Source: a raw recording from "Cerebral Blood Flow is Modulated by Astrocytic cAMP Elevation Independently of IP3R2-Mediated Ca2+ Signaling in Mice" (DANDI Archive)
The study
The authors ask whether a rise in astrocyte cAMP changes the diameter of brain blood vessels, and whether that needs calcium release through the IP3 receptor type 2 (IP3R2). bPAC, a bacterial enzyme that makes cAMP under blue light, was put into mouse cortical astrocytes by AAV. Wild-type and IP3R2 knockout mice are compared.

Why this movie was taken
It is one of several recordings of the response to a blue pulse, here in an awake male IP3R2 knockout, about 15 weeks old. Somatosensory cortex is seen from above with a one-photon macroscope. Left: fluorescence of Pink Flamindo in astrocytes, which brightens as cAMP rises; vessels are dark and single cells are not resolved. Right: smoothed change from the first 18 s (mid-grey none, white brighter, black dimmer; ±12%). Blue light is on from 18.9 to 19.9 s; an even flash then is light leaking into the camera. The clip runs 0 to 119.2 s, 150 frames, 0.8 s apart, each averaging 4 raw frames; it is an excerpt of a longer recording. Blood volume, movement and bleaching also alter brightness; motion and bleaching are uncorrected. Scale not recorded.

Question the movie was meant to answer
In a mouse lacking IP3R2, do the astrocyte cAMP signal and the dark vessels change after the blue pulse, and if so in which direction, when and where?

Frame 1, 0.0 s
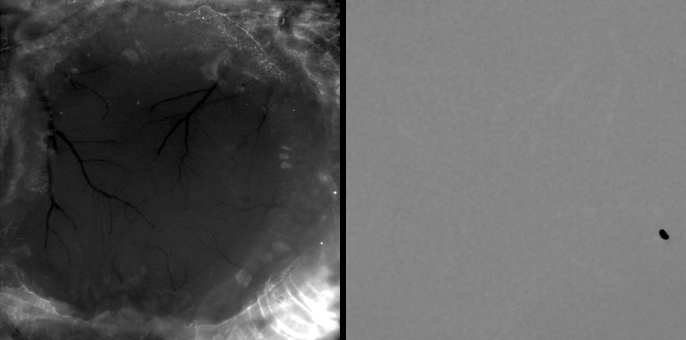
The cortex here is at rest, before any blue light, with its astrocytes near their baseline cAMP level. Astrocytes tile the tissue and wrap its vessels with endfeet, while smooth muscle around the arterioles sets their diameter. Pink Flamindo in these astrocytes gives the diffuse glow across the window. The branching surface vessels appear dark, probably because haemoglobin absorbs light and the blood carries no sensor; arteries and veins cannot be told apart with confidence from this frame.

Astrocytes normally make cAMP when receptors, such as those for noradrenaline, activate adenylyl cyclase, and phosphodiesterases break it down. The blue pulse will bypass the receptors, since bPAC makes cAMP from ATP directly. IP3R2 is the main channel releasing calcium from the astrocyte endoplasmic reticulum, so its loss tests whether cAMP can affect vessels without that release. Other calcium routes remain.

The change map is almost uniformly mid-grey, so neither cAMP nor blood volume departs clearly from the pre-pulse average. Faint pale streaks follow a few vessels, which could reflect slightly less blood in them or a small brain shift in this awake animal. Because blood absorbs light, a later dimming of the tissue could mean more blood rather than less cAMP.

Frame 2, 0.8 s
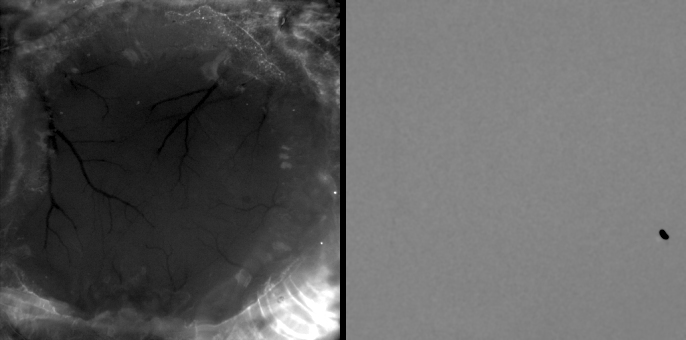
The astrocytes stay at their resting cAMP level, and the Pink Flamindo signal shows no regional rise or fall while bPAC is still in the dark. The surface vessels keep the same course and apparent width.

The one small difference is that the faint pale streaks along a few vessels have faded, leaving the tissue evenly mid-grey. Fading within 0.8 s favours a slight brain shift in this awake mouse over a change in vessel diameter, since spontaneous arteriolar vasomotion in mouse cortex usually cycles over about ten seconds. A brief fluctuation in blood volume is still possible. Either way, the change is too weak and short-lived to count as a vascular event, and it shows how small a vessel-shaped signal can appear without any stimulus. A response to the pulse should be larger than this and last over many frames.

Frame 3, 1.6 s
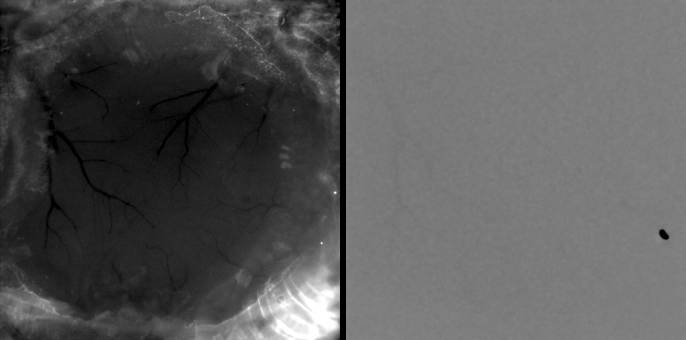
The astrocytes show no local cAMP response, as expected with bPAC still in the dark, but the blood in the surface vessels may be fluctuating slightly. Very faint dark streaks now follow the large branching vessel on one side of the window, where a little more blood would absorb more light. Their width in the raw view does not visibly change.

The streaks went from pale to absent to slightly dark over three frames, so the earlier preference for a brain shift looks too strong. A steady drift of one sign along a vessel fits the start of a slow spontaneous dilation at least as well, although movement could still produce it.

The cortex also dims by about one per cent, while tissue beyond the window dims by only about 0.3 to 0.7 per cent. Slightly more blood across the cortex would dim it while the vessels darken, though a fluctuation in illumination may account for part. Neither needs a fall in astrocyte cAMP, and both changes belong to the resting baseline.

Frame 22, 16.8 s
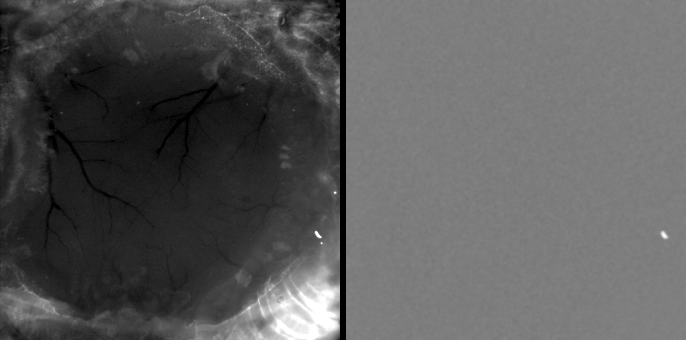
The astrocytes hold a steady resting cAMP level through almost the whole pre-pulse period. Pink Flamindo shows no regional rise or progressive drift, so cAMP production and its breakdown by phosphodiesterases are probably close to balance. An awake mouse can release noradrenaline during arousal, but no cAMP rise large enough to see here accompanies any such release. The abrupt bright spot outside the window is too sharp and stable to be astrocyte signalling and is probably debris.

The surface vessels also keep their course and apparent width. The faint dark streaks disappear, return weakly at 5.6 to 6.4 s, turn faintly pale at 7.2 to 8.0 s and are absent by 16.8 s, so the slow dilation suggested at 1.6 s did not develop. This reversal within a few seconds fits small swings in blood volume or slight brain movement.

Because the map is referenced to this same period, its average must be near zero. Its flatness over time shows a baseline flicker of only about one per cent, but the period is too short to exclude bleaching of one or two per cent over the next hundred seconds.

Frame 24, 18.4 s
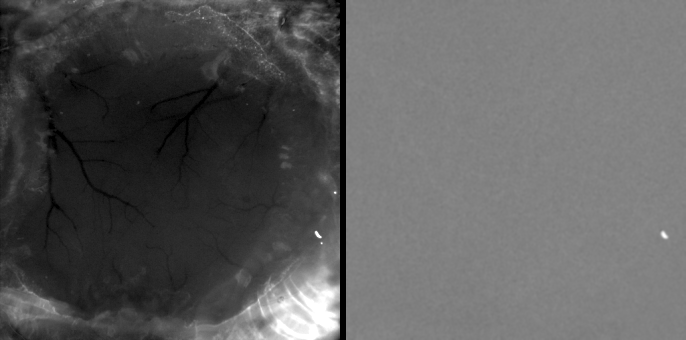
The astrocytes reach the end of the rest period with cAMP still at baseline. Pink Flamindo shows no patch of rising or falling signal, and the surface vessels keep their course and apparent width without streaks along them in the change map. The whole field becomes very slightly paler by 18.4 s, but the change is even, extends beyond the window and is no larger than the earlier one per cent flicker, so it is not evidence of cAMP synthesis. No clear flash is visible yet, so bPAC has probably received little or no blue light.

This leaves no obvious cAMP trend or vessel change under way as the pulse approaches. A later response that spreads through the tissue or follows vessels could therefore be compared with a quiet baseline. Small diameter changes, and signalling in single astrocytes, could still be missed at this resolution.

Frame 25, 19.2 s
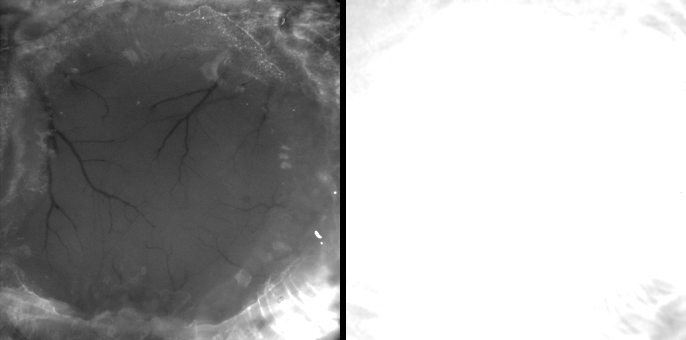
The astrocytes are now receiving the blue pulse, so bPAC has probably begun converting ATP into cAMP. Its flavin-binding BLUF domain absorbs the light and switches on the attached cyclase, without any noradrenaline receptor or IP3R2. In other work, bPAC stays active for several seconds to tens of seconds after light ends, so synthesis should outlast this pulse.

The movie cannot yet show that cAMP. Nearly the whole change map jumps past its upper limit within one frame, and the blood-filled vessels, which carry no sensor, brighten along with the tissue and the area beyond the window. That pattern fits blue light leaking into the camera, and any early Pink Flamindo rise is hidden beneath it.

The surface vessels keep their course and show no obvious change in width. Their weaker contrast comes from the added light and does not indicate constriction or blood loss.

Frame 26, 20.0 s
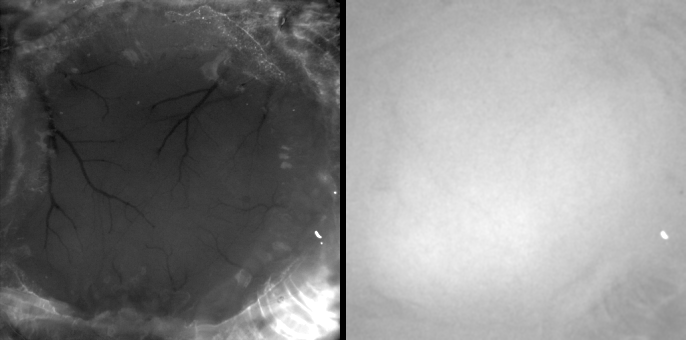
The astrocytes have probably been making cAMP for about a second, because light-activated bPAC keeps working briefly after the blue light ends, and part of this rise may now be showing. The even flash has largely collapsed, leaving a broad brightening of several per cent. It is strongest in one half of the window, without cell-sized or vessel-shaped patches. Pink Flamindo brightening across a territory of bPAC-expressing astrocytes would look like this and would not need IP3R2.

Leftover blue light cannot be excluded: the frame averages images close to the end of the pulse, tissue beyond the window is also paler than baseline, and a fixed amount of stray light gives its largest percentage change where resting fluorescence is low. A cAMP signal should persist or grow over the next frames, whereas leak should vanish.

The surface vessels regain their contrast with no obvious change in width, so no vascular response is visible yet.

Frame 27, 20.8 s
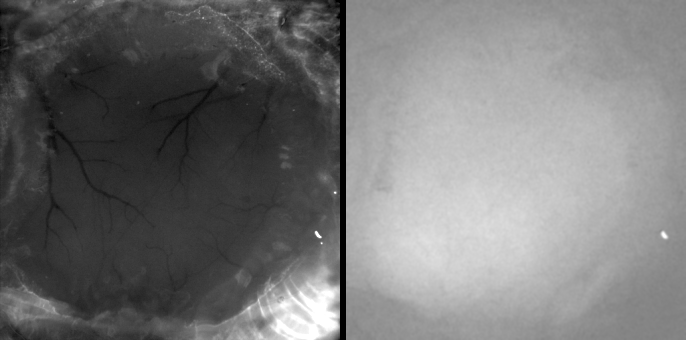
The bPAC-expressing astrocytes are probably now accumulating cAMP faster than phosphodiesterases remove it. With the blue light off, tissue beyond the window falls back close to baseline, but the cortex stays several per cent brighter, strongest in the same half as before. The brightening now roughly follows the window's outline, and small bright surface patches, which probably lack sensor, change less than the cortex around them. Leak therefore explains much of the drop since 20.0 s but not the part that remains. If this is cAMP, it needed no IP3R2.

One alternative remains: Pink Flamindo derives from mApple, and related red sensors can brighten briefly under blue light without any change in ligand. Such an artefact would fade, whereas continued bPAC synthesis should sustain or raise the signal over the coming seconds.

The surface vessels show no clear change in width, and no vessel-shaped streaks cross the brightened cortex, so no vascular response has yet appeared.

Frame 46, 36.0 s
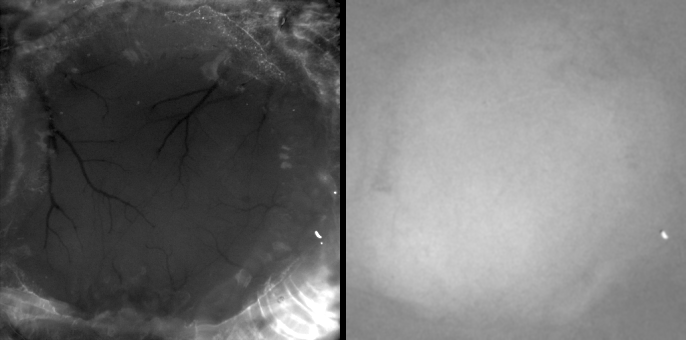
The astrocytes appear to hold raised cAMP for about 16 s after the pulse, without IP3R2. Pink Flamindo stays about 7 to 8 per cent above baseline in the stronger half of the window and 4 to 6 per cent in the other, softening slightly by 36.0 s. This plateau makes stray blue light untenable. A sensor photoartefact is also unlikely: related mApple sensors recover within hundreds of milliseconds (PMC11095934), and blue light alone brightened Pink Flamindo little in cultured cells (PMC5544736). Because the signal does not keep climbing, lingering bPAC synthesis, which decayed with a time constant of about 10 s in oocytes (PMC8522238), is probably balanced by phosphodiesterase breakdown, or the sensor is near saturation.

The vessels may take on slightly more blood at times, but show no sustained response. Dark streaks follow both large trees at 22.4 to 24.0 s, give way to a faint pale streak at 27.2 s, return on both at 28.8 to 29.6 s and are largely gone by 36.0 s. These swings are larger than the baseline ones, as brief dilations would be, but a slight sideways shift of the vessels accompanies them, so movement may contribute. Relief-like edges outside the window at 33.6 s also suggest that the mouse moved.

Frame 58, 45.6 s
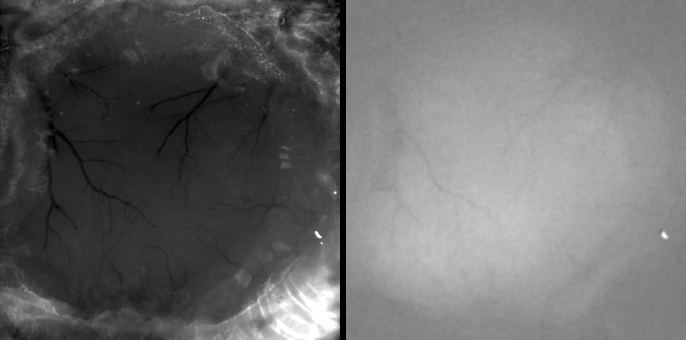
The surface vessels now probably hold slightly more blood for a sustained stretch, as slight dilation would cause, while the astrocytes still hold raised cAMP. From 37.6 s both vessel trees stay darker than the tissue beside them in every frame, most clearly at 38.4 to 40.0 s and again at 45.6 s. The streaks weaken at 40.8 s but do not reverse. The vessels' contrast against the cortex deepens by about 7 per cent on average and 14 per cent at its peak, against a baseline scatter of about 2 per cent. The vessels do not shift sideways and no ridged edges appear outside the window, which argues against brain movement. Vessels lacking sensor would also brighten less than tissue, but the cortical signal was no weaker at 28 to 36 s, when their contrast was nearly normal. Apparent widths rise by only about 1 to 2.5 per cent in most segments, at the limit of detection, and a spontaneous dilation remains possible.

The astrocytes' cAMP has probably begun a slow decline about 26 s after the pulse, as bPAC switches off and phosphodiesterases overtake it. Pink Flamindo in the stronger half falls from about 7.5 per cent at 37.6 s to about 5 per cent. More blood or bleaching could add to this drop.

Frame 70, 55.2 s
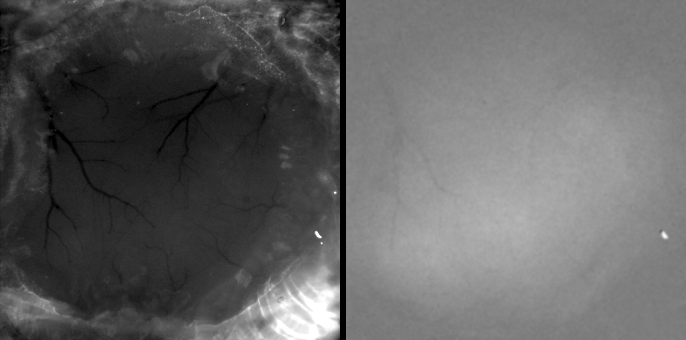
The astrocytes' cAMP now appears to be falling more clearly, about 35 s after the pulse, as phosphodiesterases probably remove it faster than fading bPAC makes it. Pink Flamindo falls to about 3.5 per cent above baseline where it was strongest, a little under half its plateau. The half that responded less is near 1 per cent, under a third of its plateau even if a slow downward drift is allowed for. The response is therefore not shrinking in the same proportion everywhere: where more cAMP was made it seems to last longer, or a near-saturated sensor there reports the fall late. Tissue outside the window also dims slightly, so bleaching or illumination drift probably accounts for part of the fall.

The vessels keep a weaker excess of blood that is now wearing off. Both trees stay slightly darker than the tissue beside them up to 52.0 s, faintly at 47.2 s and more clearly at 52.0 s on one tree. They come close to baseline at 52.8 to 54.4 s and darken again at 55.2 s, less on the second tree. The vessels scarcely shift sideways, so slight dilation with small swings fits better than movement, though its link to cAMP is unproven and raw widths do not clearly change.

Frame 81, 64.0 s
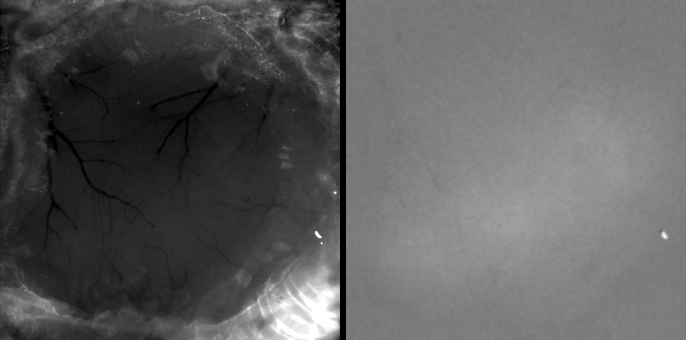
The astrocytes continue to clear cAMP about 44 s after the pulse, with phosphodiesterases probably now well ahead of any remaining bPAC synthesis. Pink Flamindo is close to baseline in the half that responded less, and only a weak band of about 1.5 per cent remains where the response was strongest. The fall is uneven: the cortex is slightly brighter at 56.8 s, settles lower from 57.6 to 61.6 s, brightens briefly at 62.4 s and drops again by 64.0 s. Bleaching could also contribute to the slow part, so this is not a pure measure of cAMP clearance.

The vessels' slight excess of blood nearly disappears as cAMP falls. Dark streaks vanish when the tissue brightens at 56.8 s, return weakly at 57.6 to 60.0 s, are absent from 60.8 to 62.4 s, and return faintly, mainly along one tree, when the cortex dims at 63.2 to 64.0 s. Vessels darkening as the cortex dims fits small swings in blood volume, and the vessels scarcely shift sideways. Raw vessel widths do not clearly change.

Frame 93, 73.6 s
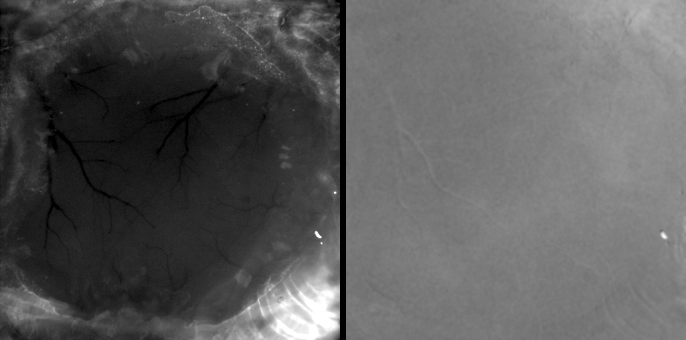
The astrocytes have probably cleared most of the extra cAMP by about 54 s after the pulse. Pink Flamindo rebounds slightly at 65.6 s, then fades until the band of strongest response is barely distinguishable. Phosphodiesterase breakdown fits the gradual part, with bleaching a possible contributor. The further drop at 73.6 s, of a little over one per cent across most of the window, takes most of the cortex slightly below its pre-pulse average. It is too abrupt and too closely tied to movement to read as clearance.

The vessels now probably hold slightly less blood than at rest. Pale streaks begin along both large trees at 70.4 s and are clear by 71.2 s, when the cortex brightens slightly and no displacement of the vessels is detectable, as mild constriction would appear. From 72.0 s tissue beyond the window brightens by up to three per cent on one side and gains relief-like edges, and by 73.6 s the vessels are shifted sideways, so the sharp streak along one tree at that moment is at least partly brain movement. Raw widths do not clearly change.

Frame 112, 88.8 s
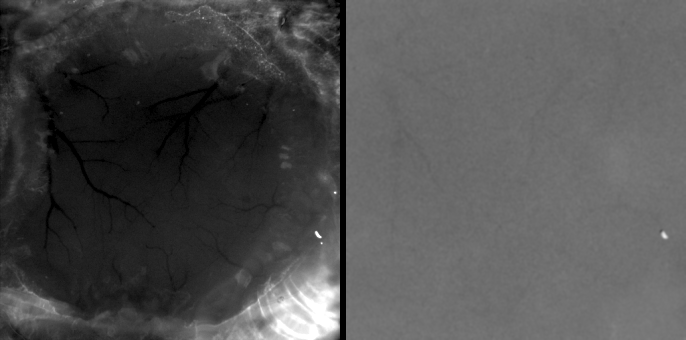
The astrocytes have probably returned their cAMP close to resting level about 69 s after the pulse. Pink Flamindo rises slightly at 75.2 and 80.0 s, then fades until the whole field lies one to two per cent below its pre-pulse average. Tissue beyond the window dims too, so bleaching or illumination drift explains this better than a true cAMP undershoot. One small patch of cortex stays faintly brighter than its surroundings, possibly the last cAMP to clear, though local optical differences could also produce it.

The vessels may hold less blood for several seconds. Pale streaks follow both large trees and a smaller vessel at 74.4 to 76.0 s, weaken by 79.2 s and have gone by 80.0 s. They continue the paleness that began at 70.4 s, before the movement, so a constriction of several seconds is plausible. However, the vessels stay slightly displaced and tissue outside the window stays brighter until about 78 s, so movement also contributes. The vessels then swing slightly dark at 80.8 s, and faint dark streaks return at 88.0 to 88.8 s. Raw widths show no clear change, and no sustained vascular change is established here.

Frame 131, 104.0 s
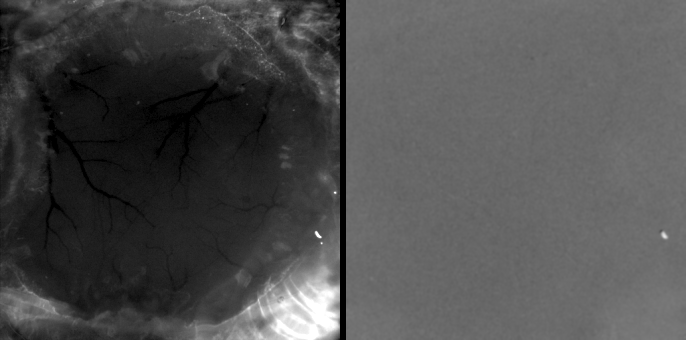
The astrocytes now seem to be back near resting cAMP, about 84 s after the pulse, with phosphodiesterases having probably removed the extra bPAC product. Pink Flamindo stays roughly level, slightly below its pre-pulse average, with swings of only about one per cent. The small cortical patch that stayed brighter at 88.8 s fades into its surroundings by about 96 s, which fits the last cAMP clearing, though such a weak difference could be optical. The remaining deficit is almost even across the field and still looks more like bleaching or illumination drift than an undershoot.

The vessels show another small, reversible fluctuation. Dark streaks fade by 91.2 s, faint pale ones follow both large trees by 99.2 to 101.6 s, and they are nearly gone by 104.0 s. This slow change of sign could be spontaneous vasomotion, but the cortex does not clearly brighten with the pale streaks, so movement remains possible. Raw widths do not clearly change, and the earlier pale episode at 76.0 s now looks less like a specific late constriction.

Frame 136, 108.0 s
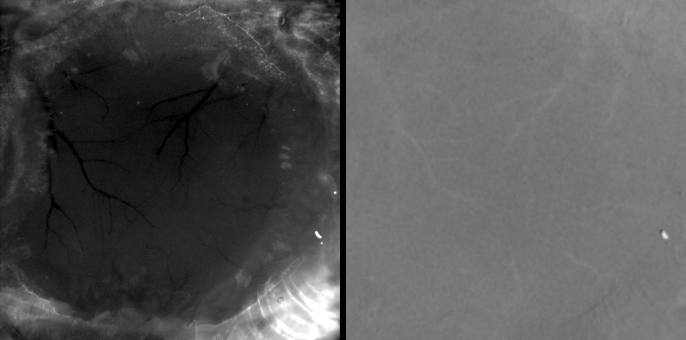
The astrocytes show no sign of a second cAMP response about 88 s after the pulse, although the cortex brightens by about one per cent. It rises at 106.4 s, falls back at 107.2 s and rises again at 108.0 s, still about one per cent below its pre-pulse average. The change is shared by most of the window and by tissue beyond it, which brightens most on one side, so it is probably not new cAMP. Because bleaching cannot reverse, the part of the earlier deficit that recovers must be something else, such as a shift in illumination, focus or blood volume. The rest may still be bleaching.

The surface vessels may again hold slightly less blood. Pale streaks start faintly by 105.6 s, and by 108.0 s follow both large trees and finer branches, while the cortex is brighter, as in a brief, widespread constriction. Tissue outside the window brightens unevenly and gains relief-like edges, however, so movement remains at least as likely. Raw widths do not clearly change, and this recurrence further weakens any link between such streaks and the pulse.

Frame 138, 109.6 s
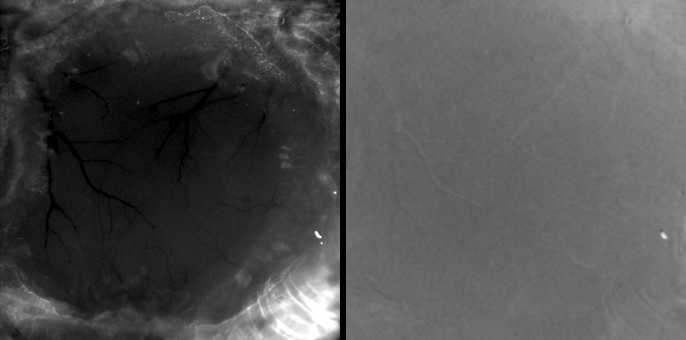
The awake mouse has probably moved, shifting the brain slightly sideways, and astrocyte cAMP need not have changed. The pale streak along the large vessel narrows and sharpens by 109.6 s and gains a dark border, while a neighbouring branch of the same tree shows dark and pale lines side by side. A displaced vessel covers tissue on one side and uncovers it on the other, whereas constriction should leave pale margins without dark partners. The shift is the largest in the clip up to this point, and ridged edges appear outside the window at the same moment. The other large tree stays about as pale as at 108.0 s, so a simultaneous fall in blood content in both trees is not excluded.

The cortex also loses its recent brightening within 1.6 s, dimming by about one and a half per cent while tissue beyond one edge stays brighter. That is too fast and too closely tied to movement to be cAMP clearance, and it supports the view that the rise at 106.4 s was not new cAMP.

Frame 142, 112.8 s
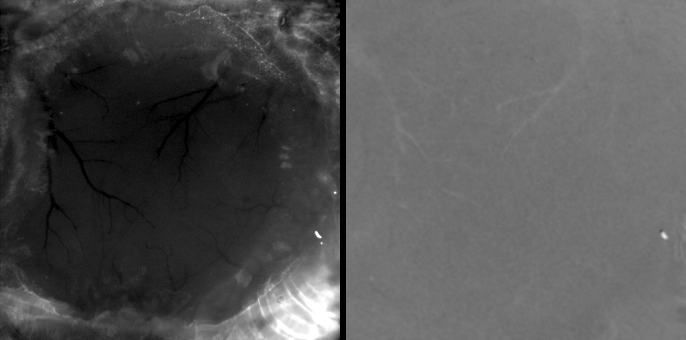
The surface vessels probably hold slightly less blood than at rest, although some brain movement persists. As the ridged edges outside the window fade between 109.6 and 112.0 s, pale streaks strengthen along both large trees, reaching the fork and side branch of the second, and also follow a small vessel nearby. By 112.0 s they lack the obvious dark partners seen at 109.6 s, which fits mild arteriolar constriction or lower blood content better than a sideways shift alone. The vessels remain displaced by about half as much as at 109.6 s, however, so displacement or a focus change could still contribute. By 112.8 s the streaks weaken slightly on both trees and break up along the lower part of the first, so the change is not uniform, and raw widths do not clearly change.

The astrocytes show no new cAMP response about 93 s after the pulse. The cortex brightens by only about one per cent, almost evenly, within earlier swings. Slightly less blood could contribute.

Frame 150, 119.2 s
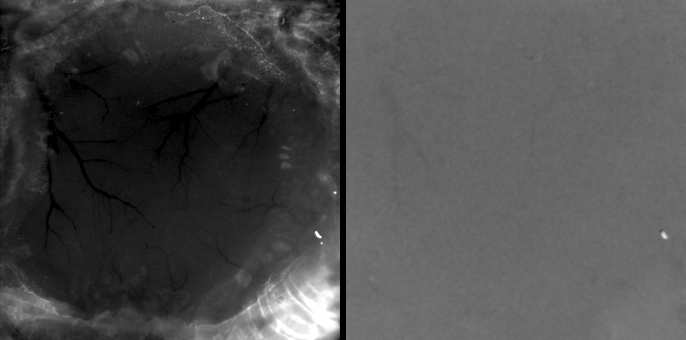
The surface vessels end the clip near their resting state. The pale streaks almost vanish within 0.8 s of 112.8 s, dark ones follow both trees at 114.4 s, fade by 116.0 s, then return faintly by 117.6 to 119.2 s, mainly on the first tree. Arteriolar muscle rarely relaxes that fast, and the vessels' sideways displacement disappears at the same moment, so movement probably produced much of the earlier paleness. The last dark streaks could be slightly more blood, but raw widths do not clearly change.

The astrocytes remain near resting cAMP about 99 s after the pulse. The dimming of about one per cent since 112.8 s is nearly even and extends beyond the window, so it is not evidence of a cAMP undershoot.

Overall, this knockout mouse shows a broad signal rise after the pulse that fades over about a minute, probably cAMP made without IP3R2. Both vessel trees also stay slightly darker than the cortex from 37.6 to 52.0 s, longer than any such run before the pulse or after 80 s, which fits a small, late increase in blood. The quicker flicker around it resembles the baseline in kind, and a pulse-driven dilation is not proven.

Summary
Astrocytes normally set their cAMP by balancing receptor-driven adenylyl cyclase against phosphodiesterases; here bPAC makes cAMP directly. Pink Flamindo stayed near baseline until 18.4 s, apart from roughly one per cent flicker. The flash at 19.2 s also brightened sensor-free vessels and tissue outside the window, so it was mostly leaked light. From 20.8 s the cortex stayed brighter, by about 8 per cent in one half of the window and 5 per cent in the other. It held through 36.0 s, was declining by 45.6 s, and was largely gone by 73.6 s. This probably reflects bPAC synthesis outlasting the light, then phosphodiesterases overtaking it, though bleaching or illumination drift may have added to the fall. By 104.0 s the field lay about two per cent below baseline.

The vessels flickered darker after the pulse (22.4 to 24.0, 28.8 to 29.6 s), then stayed darker than the tissue beside them in both trees from 37.6 to 52.0 s. They turned pale from 70.4 to 79.2 s and again from 105.6 to 112.8 s, mostly during movement, and ended near baseline.

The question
The movie answers this partly. In this IP3R2 knockout, the presumed astrocyte cAMP signal rises broadly after the pulse, visible at 20.8, 36.0 and 45.6 s, and has gone by 104.0 s. A slow sensor photoartefact is unlikely, because blue light alone brightened Pink Flamindo little in cultured cells (PMC5544736), but it is not excluded here without a bPAC-free control.

The vessels probably take on slightly more blood late in the plateau. Their contrast against the cortex deepens by about 7 per cent from 37.6 to 46.4 s, peaking at 39.2 s, without sideways movement, then wears off by about 60 s. The cortical signal was no weaker at 28 to 36 s, when vessel contrast was nearly normal, so the absence of sensor from the blood does not explain it. Slight dilation would fit, but widths rise by no more than about 1 to 2.5 per cent, and spontaneous vasomotion is not excluded. A second recording of this mouse shows only a weaker, interrupted change of the same sign. One tree looks thicker in the raw frames at 104.0 and 119.2 s, but dim tissue reaching the display's black level is likelier than dilation. Two wild-type recordings and another knockout also show vessels darkening against tissue after the pulse, by varying amounts, so single recordings cannot settle whether IP3R2 is needed.

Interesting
1. The response is uneven: one half of the window brightens more and stays bright longest, reaching half its plateau about 5 to 7 s later. Astrocytes there may carry more bPAC or receive more light. The unevenness is fairly certain, its cause is not. Post-mortem bPAC and sensor maps, plus measured illumination, would test this.

2. The signal holds for roughly 15 to 25 s, then falls over about 30 s. This could mean synthesis balanced by phosphodiesterases, or a saturated sensor. bPAC activity decays with a time constant of about 10 s in oocytes (PMC8522238). I am moderately confident of the timing, less of the mechanism. Graded pulses, phosphodiesterase inhibitors and a cAMP-insensitive sensor would separate these.

3. Probable movement (72.8 to 78.4 and 108.8 to 112.8 s) brings no lasting cAMP rise. In other work, a startling air puff released noradrenaline and raised astrocyte calcium without detectable cAMP, whereas prolonged vigilance raised cAMP (PMC6981284), so brief movement here may simply be too short. Confidence is low, because behaviour was not shown. Motion-corrected imaging with treadmill, pupil and noradrenaline-sensor recordings, with and without beta-blockers, would test it.

